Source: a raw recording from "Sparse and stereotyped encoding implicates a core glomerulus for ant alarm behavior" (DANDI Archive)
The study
The authors image odour-evoked calcium signals in the antennal lobe, the first smell centre of the brain, of living clonal raider ants (Ooceraea biroi). They ask how alarm pheromones are represented across its glomeruli, and how alike this is between individuals.

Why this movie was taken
It is one of many recordings in which ants received alarm pheromones, general odorants or paraffin oil (control); it was not chosen for what it shows. Here a worker, 98-104 days into adulthood, received the alarm pheromone 4-methyl-3-heptanone (12%) from 2.3 to 7.3 s. Olfactory sensory neurons express GCaMP6s (ObirOrco-QF2, 15xQUAS-GCaMP6s), brighter when calcium rises. Two-photon imaging of the right lobe; up is lateral, right anterior, though the picture may be rotated or mirrored. Left: fluorescence, dim planes brightened. Right: rise over the first two volumes, black 0% or less, white +161%; falls are not shown. Both are maximum projections of 8 planes, 15 µm apart (35-140 µm deep), so depth is lost. Sideways shifts were corrected; depth drift or tissue movement can still cause speckle, patches or bright edges. 40 frames, about 1.2 s apart, 0-47.18 s; 0.385 µm per pixel.

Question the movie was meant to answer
Does fluorescence in the antennal lobe change around the odour, and if so where, when and for how long?

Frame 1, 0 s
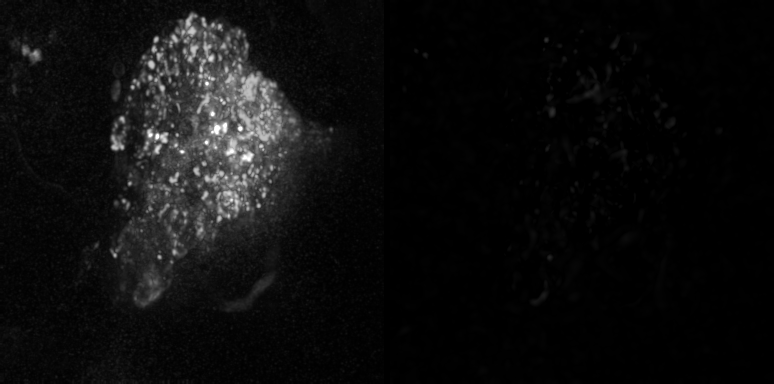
The antennal lobe is at rest, about 2 s before the alarm pheromone arrives. Olfactory sensory neurons in the antenna send their axons here through the antennal nerve. In insects generally, neurons using the same odorant receptor converge on one glomerulus, where they synapse with projection and local neurons; clonal raider ants have roughly 500 glomeruli. Receptors work with the co-receptor Orco as odour-gated cation channels, so a matching odour makes the neurons fire and calcium enter their terminals. Because GCaMP6s is driven by Orco, the signal here reports sensory input, not the lobe's output neurons. The experiment asks which glomeruli 4-methyl-3-heptanone recruits, and for how long.

Baseline fluorescence fills the lobe's neuropil, with rounded territories near its narrow end that are probably glomeruli, though stacked depths overlap. The many intense puncta may be axonal swellings or terminals rich in indicator, or perhaps autofluorescent or aggregated material in this old worker; resting brightness alone does not mean activity. The change map holds only faint specks and short streaks, with no glomerulus-shaped rise. This volume is part of its own baseline, so a near-zero map is expected, and these traces set the noise level that a true response must exceed.

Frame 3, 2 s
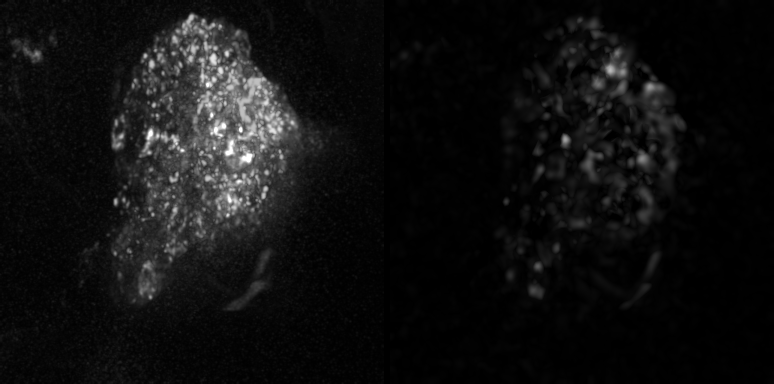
The lobe has reached the moment of odour onset, but this frame does not yet show a clear sensory response. Scattered patches of GCaMP6s rise have appeared across much of the neuropil, strongest along the flank away from the narrow end. If 4-methyl-3-heptanone has already reached the antenna, some could be early calcium entry into receptor neuron terminals, since volume timing places this frame almost exactly at 2.3 s.

Tissue movement probably explains much of it. The puncta have rearranged, and the rounded profile at the lobe's narrow end and the curved band outside the lobe had already changed shape by about 1 s, before the odour. That band also lights up in the change map, which suggests that different depths have entered the imaged planes. This is also the first volume outside its own baseline, so some increase in the map is expected. Sensory input should persist in fixed, glomerulus-sized territories during exposure.

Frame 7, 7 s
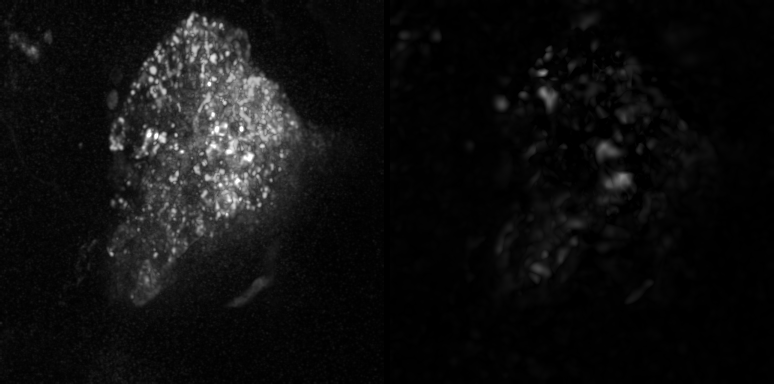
The lobe probably begins to respond to the alarm pheromone late in the exposure: by 7 s, two compact central territories and one nearer the lateral edge have risen within a single volume. Each brightens far more than most of the lobe does, in the fluorescence itself as well as in the change map. Receptor neurons tuned to 4-methyl-3-heptanone would do this by loading calcium into the terminals of a few glomeruli. A start some 4 to 5 s after the odour command is late for receptor neurons, but odour travel to the antenna may account for some of it. Two other ants given the same odour also first brightened clearly at about 5 to 8 s, and a second trial in this ant brightened the same three places.

Earlier changes look different. The rises present at onset barely change by 4 s and are spread over the flank, so they are probably displaced tissue. A patch at 6 s lies about 10 µm further medial than the central pair; it could be a neighbouring glomerulus or another depth of the same one.

The tissue also moves at 7 s: a rounded body appears just outside the lobe and the flank rises vanish within one volume. Motion could therefore contribute, most of all at the lateral site near that body.

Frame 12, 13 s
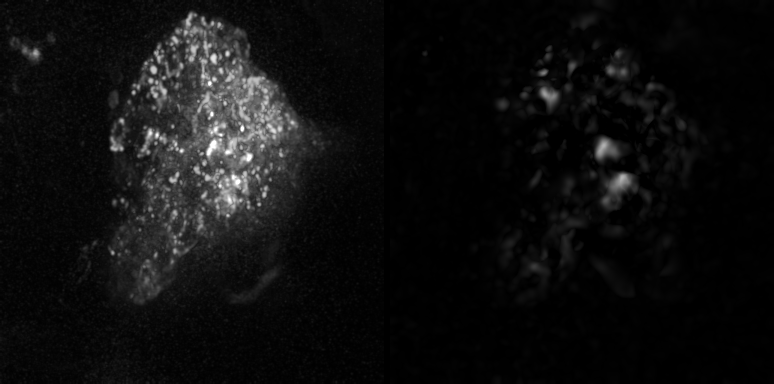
A small, probably genuine sensory response now stands out: two neighbouring central territories, each about 6 to 7 µm across at half height, and a third near the lateral edge hold raised GCaMP6s signal. The more medial of the pair peaks at about +105% at 8 to 10 s and is already dimming by 13 s, while its partner keeps climbing to about +85% at 13 s; the lateral-edge site holds at +50 to +75%. Meanwhile the rest of the map is comparatively quiet, as expected if pheromone-tuned receptor neurons load calcium into the terminals of only a few glomeruli. Sparse input fits other work, in which 4-methyl-3-heptanone activated a median of two to four glomeruli per ant (PMC11265976).

The signal outlasts the odour by almost 6 s. Lingering pheromone, prolonged firing or slow calcium clearance could explain this, and slow returns over several seconds are also known in ant projection neurons (PMC2841603). A second trial of this odour in the same ant brightened the same three places, whereas a weak dose of another alarm pheromone did not, which makes a chance depth shift less likely.

Motion still intrudes. At 11 s a diffuse rise crosses the lateral and anterior neuropil, and the patch medial to the pair reappears, so the pair's apparent stretching is partly that neighbour. The lateral-edge site is the least secure, beside streaky puncta and the rounded body.

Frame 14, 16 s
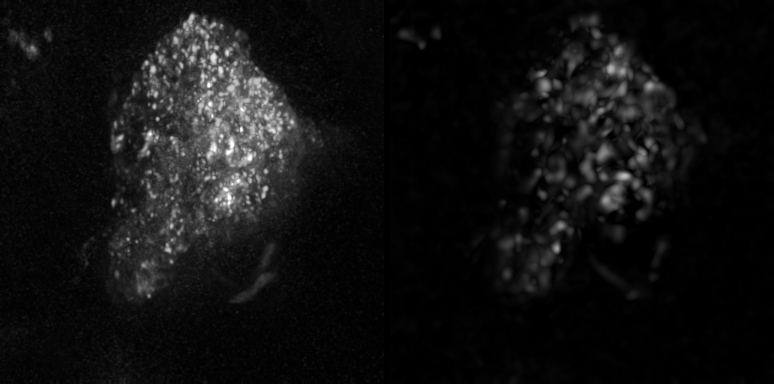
The probable pheromone response is fading, 7 to 8 s after odour offset, while tissue movement makes the rest of the lobe noisier. The lateral-edge site dims steadily in place from 13 s. The more medial central territory has lost most of the fluorescence it gained by 8 to 10 s, and its partner is dimmer at 15 s and again at 16 s. Calcium pumped out of receptor neuron terminals as pheromone input ends would do this, although a depth shift could add to it. The curved pieces beside the medial territory are partly the neighbour site, about 10 µm further medial, which brightens as the tissue shifts and so makes one territory seem to stretch and break.

The small rises that spread through almost the whole lobe, including its narrow end, are probably not late recruitment of receptor neurons. They begin at 15 s, long after the odour stopped, and lie among puncta that blur and rearrange. A cluster and a curved band outside the lobe brighten in the change map at the same time, so the brain has probably shifted in depth.

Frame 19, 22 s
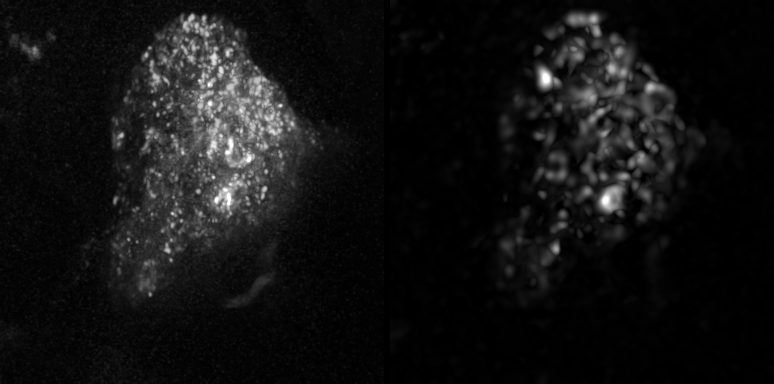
The response to the pheromone is nearly over, while the lobe is probably being carried back and forth in depth and sets most of the remaining rises. The medial central territory and the early lateral-edge site have sunk close to their starting fluorescence by 19 to 22 s. The lateral member of the pair lasts longest: it weakens at 18 to 19 s, is bright again at 21 s and falls by 22 s, about 14 s after odour offset. Lingering pheromone or prolonged firing could sustain it, but the rebound suggests that motion modulates the signal.

Two strong flares are different places, not returns of the first responders. One lies about 10 µm medial to the central pair and is at its strongest at 22 s; the other sits at the lateral edge, about 5 µm from the early site, and flares at 19 and 22 s. Almost the same rings and specks recur across the lobe when the lateral-edge flare appears, as if tissue revisits one position. Terminals emptying of calcium would not flare in this way, so neither is good evidence of pheromone input, although a slow response in a neighbouring glomerulus cannot be excluded for the medial one.

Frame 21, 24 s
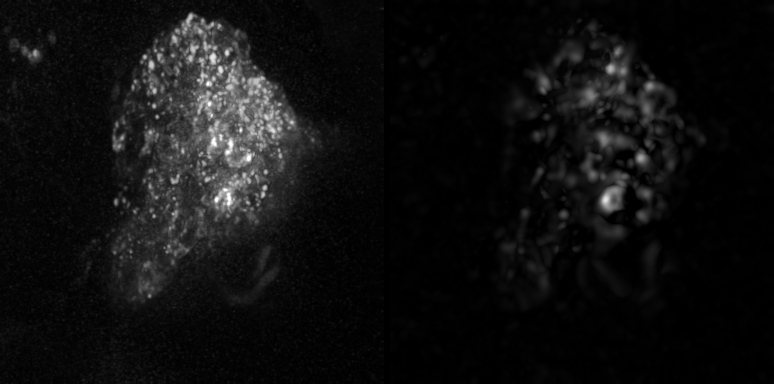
The lobe probably moves to a different depth between 23 and 24 s, and most of its apparent GCaMP6s rises fade with that move. The lateral-edge flare and the mesh of rings and streaks hold through 23 s, then dim together within one volume. At the same moment the single band outside the lobe becomes a pair of curved strips and the narrow end changes outline. Calcium clearing independently from many glomeruli would not be expected to keep such close time with tissue outside the lobe. The lateral member of the central pair also goes on dimming, about 17 s after odour offset.

The exception is the neighbour site about 10 µm medial to the pair, which weakens at 23 s but stands out again at 24 s as a rim around a dimmer core. In several insects receptor axons end mainly in a glomerulus's outer layer, so the rim could be one glomerulus with raised terminal calcium. Displaced bright tissue could make the same shape, particularly with an adjoining zone showing no rise. This is not where the clearest rises stood at 8 to 13 s, so its survival is weak evidence of lasting pheromone input.

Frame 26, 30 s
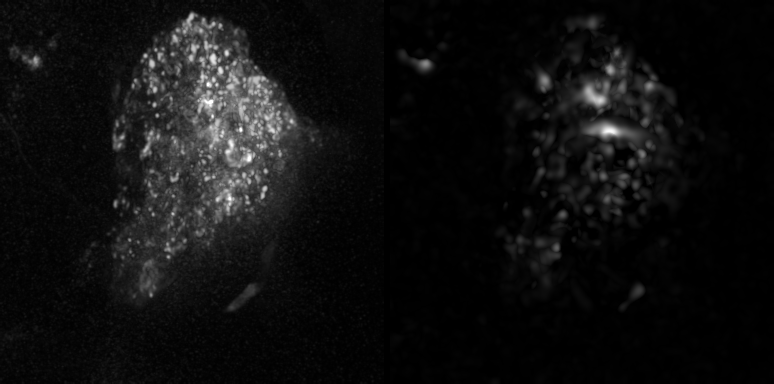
The lobe probably moves in depth again by 30 s, and the rise at the neighbour site medial to the central pair disappears. Its GCaMP6s signal waxes and wanes between 25 and 28 s, weakens by 29 s and breaks into specks at 30 s, as the puncta beneath it also lose brightness. Calcium extrusion could contribute, but outside the lobe the paired strips reduce to mainly one short rod over the same volumes, which terminal calcium would not explain. The lateral member of the pair drops to its pre-odour fluorescence in the same volume, so here too the last step down cannot be assigned to calcium alone.

A patch in the lateral neuropil strengthens at 29 s, and a smooth, lens-shaped rise appears beside it within one volume at 30 s, about 23 s after odour offset. Spontaneous receptor neuron firing could load terminals that quickly, but the lens is long and thin rather than glomerulus-shaped, and nearby puncta change with it. It is more likely displaced tissue than a late odour response, unless it persists.

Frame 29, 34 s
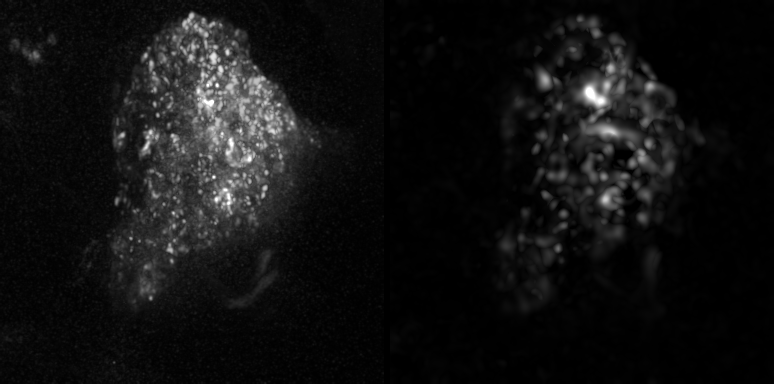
The lobe's GCaMP6s rises are still probably set more by tissue moving through the imaged planes than by sensory input. The lens-shaped rise holds at 31 s, nearly vanishes at 33 s, then returns weaker in the same place at 34 s. Two bursts of receptor neuron firing could do this, but a thin, elongated structure slipping in and out of a plane is more likely. Outside the lobe, the strips also keep changing shape, though not in step with the lens; planes caught at different phases of movement could explain that mismatch.

The neighbour site medial to the central pair reappears as a C-shaped rise by 31 s and persists. Losing and regaining its signal in single volumes points to depth, not to calcium being cleared and reloaded.

The lateral patch tightens and brightens in place through 33 and 34 s. Terminal calcium from spontaneous firing could produce this, but at about 27 s after odour offset it is poor evidence of pheromone input.

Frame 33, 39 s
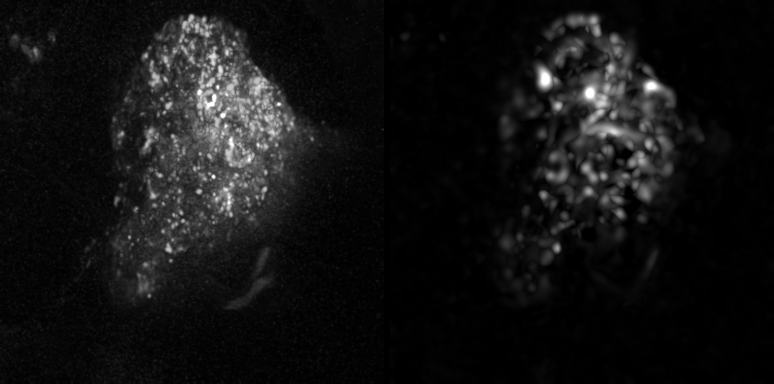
The lobe probably keeps swinging through the imaged planes, but three small lateral sites now hold a steadier GCaMP6s rise. The posterior-flank site, where the lateral edge flared at 19 and 22 s, strengthens from 34 to 36 s and stays high to 39 s, and the spot on an arc at the anterior edge brightens more gradually. Both are brightest when the whole lobe lies furthest from its starting position, as it also did at 19 and 22 s, so shifted bright puncta explain them better than receptor neuron firing. Between them, the lateral patch narrows from two lobes to one compact spot; spontaneous firing could load these terminals, but about 30 s after odour offset it is unlikely to be pheromone input.

Elsewhere, the rises come and go. The lens vanishes at 35 s and returns at 38 s in the same place. Outside the lobe, the upper strip fades by 36 s and is clear again by 39 s, so the two are more nearly in step than I noted before, which favours motion. The neighbour site medial to the central pair vanishes at 35 s, returns broader at 36 s and fragments at 39 s; calcium clearance alone cannot explain that rebound.

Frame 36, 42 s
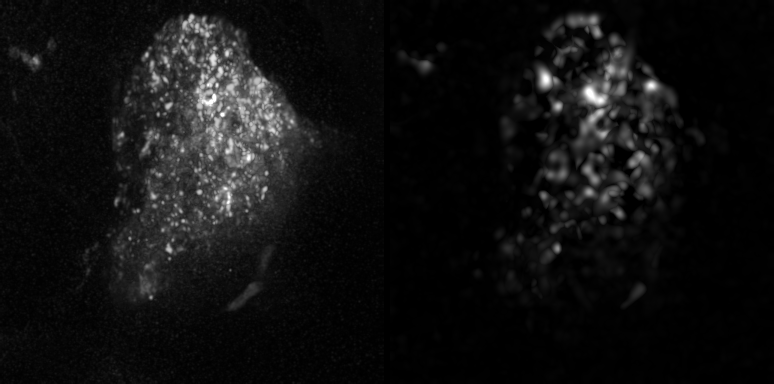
The lobe probably holds near one depth until 41 s, then swings to another by 42 s. The lens stays bright to 41 s and is gone one volume later, just as the upper strip outside the lobe fades, the lower becomes a short rod in the change map, and a separate cluster beyond the lobe lights up. Receptor neuron calcium would not explain those outside changes, so the lens now looks still more like displaced tissue.

The lateral patch stays bright, but spreads from one spot back into two lobes with the same swing. Its earlier narrowing was therefore probably also set by depth. The posterior-flank and anterior-edge sites dim slightly with the swing, as expected if their brightness follows the lobe's position; some lasting calcium there cannot be excluded.

At the neighbour site medial to the central pair, a compact rise flares at 40 s and breaks up by 41 s. Brief spontaneous firing is possible, but brighter puncta appear beneath it, and at about 33 s after odour offset it is weak evidence of pheromone input.

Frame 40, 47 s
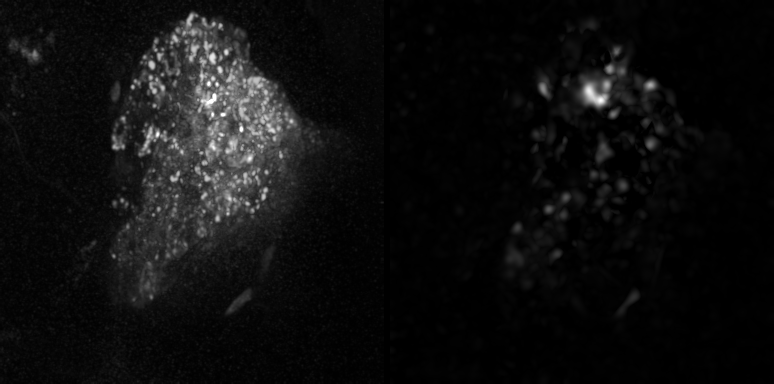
The lobe probably ends the recording with another abrupt depth swing, this time back toward its baseline position. The lens returns at 44 s, lengthens into an arched band by 45 to 46 s, then vanishes at 47 s along with most rises across the neuropil. Puncta and the lobe's outline rearrange in that same volume, so tissue displacement explains the loss better than calcium clearing from many receptor terminals at once. The arch crosses an area far wider than one glomerulus, making it probably a displaced tissue boundary.

The posterior-flank site nearly disappears and the anterior-edge site weakens, which confirms that both depended mainly on the lobe's position. The lateral patch instead survives as a hook with a diffuse halo. Outlasting the swing makes real terminal calcium there more plausible, but about 40 s after odour offset it would more likely be spontaneous firing than pheromone input.

Overall, the best evidence for input from 4-methyl-3-heptanone is the central pair, probably with the early lateral-edge site: these rose by 7 s, peaked between 8 and 13 s and faded over roughly the next 10 s. With the lobe nearer its starting position, the medial territory's rise is almost gone and its partner's is weak. Motion produced most of the later rises and could still hide smaller responses.

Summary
Olfactory sensory neurons send axons from the antenna into the antennal lobe. In insects generally, those sharing a receptor converge on one glomerulus. A matching odour opens Orco-containing channels, the neurons fire, and calcium enters their terminals, so GCaMP6s here reports sensory input.

The lobe was already moving by about 1 s, before the odour, and scattered rises at 2 s changed little during early exposure. By 7 s two neighbouring central territories and a third near the lateral edge rose together. The medial one of the pair peaked at about +105% at 8 to 10 s and returned close to its starting fluorescence by 19 to 22 s; its partner reached about +85% at 13 s and was still bright at 21 s; the lateral-edge site had faded by about 19 s. From 15 s, depth motion raised many other places. A neighbour site about 10 µm medial to the pair, seen first at 6 s, came and went until about 40 s, and flank and edge spots brightened when the lobe lay far from its starting position. A lateral patch strengthened from 29 s and persisted to 47 s, while most other rises vanished in the last volume.

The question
Yes, probably: fluorescence rises around the odour in two central territories and, less securely, at one site near the lateral edge. The rise appears by 7 s, 4 to 5 s after the odour command, is clearest from 8 to 13 s and fades by roughly 15 to 22 s. Motion at 7 s coincides with the onset, so this trial alone would not settle it. A second trial of 4-methyl-3-heptanone in the same ant, however, raised the same three places, with similar timing and a slow decay. A 0.75% 6-methyl-5-hepten-2-one trial in this ant did not, despite similar motion. No paraffin oil trial was available for comparison. So few sites fit the sparse coding found in other work, with a median of two to four responding glomeruli per ant (PMC11265976). No lobe-wide response is evident. Most later rises follow movement, which could also hide smaller responses.

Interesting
1. The response starts late and outlasts the odour by about 7 to 14 s. Two other ants given the same odour also first brightened at about 5 to 8 s and decayed slowly. Odour travel could explain part of the delay, and lingering pheromone, prolonged firing or slow calcium clearance the persistence. I am fairly confident of the central response, but not of the cause of its duration. Measuring odour at the antenna, with a calcium-insensitive red marker in the same axons, would separate these.

2. The lateral patch rises late and survives the swings at 42 and 47 s. It could be spontaneous firing in one receptor neuron type, though its shape changes with depth. Confidence is low. Longer odour-free recordings, with the antenna intact and then silenced, would test whether it needs sensory input.

3. The lobe seems to return repeatedly to the same depths, with abrupt swings between them. Muscle contraction, gut movement or haemolymph pumping might drive this. I am fairly confident of the motion, but not of its cause, and since it began before the odour, the pheromone did not start it. Filming the body and tracking a structural marker at finer depth steps, with and without pheromone, would identify the source and show whether alarm alters it.

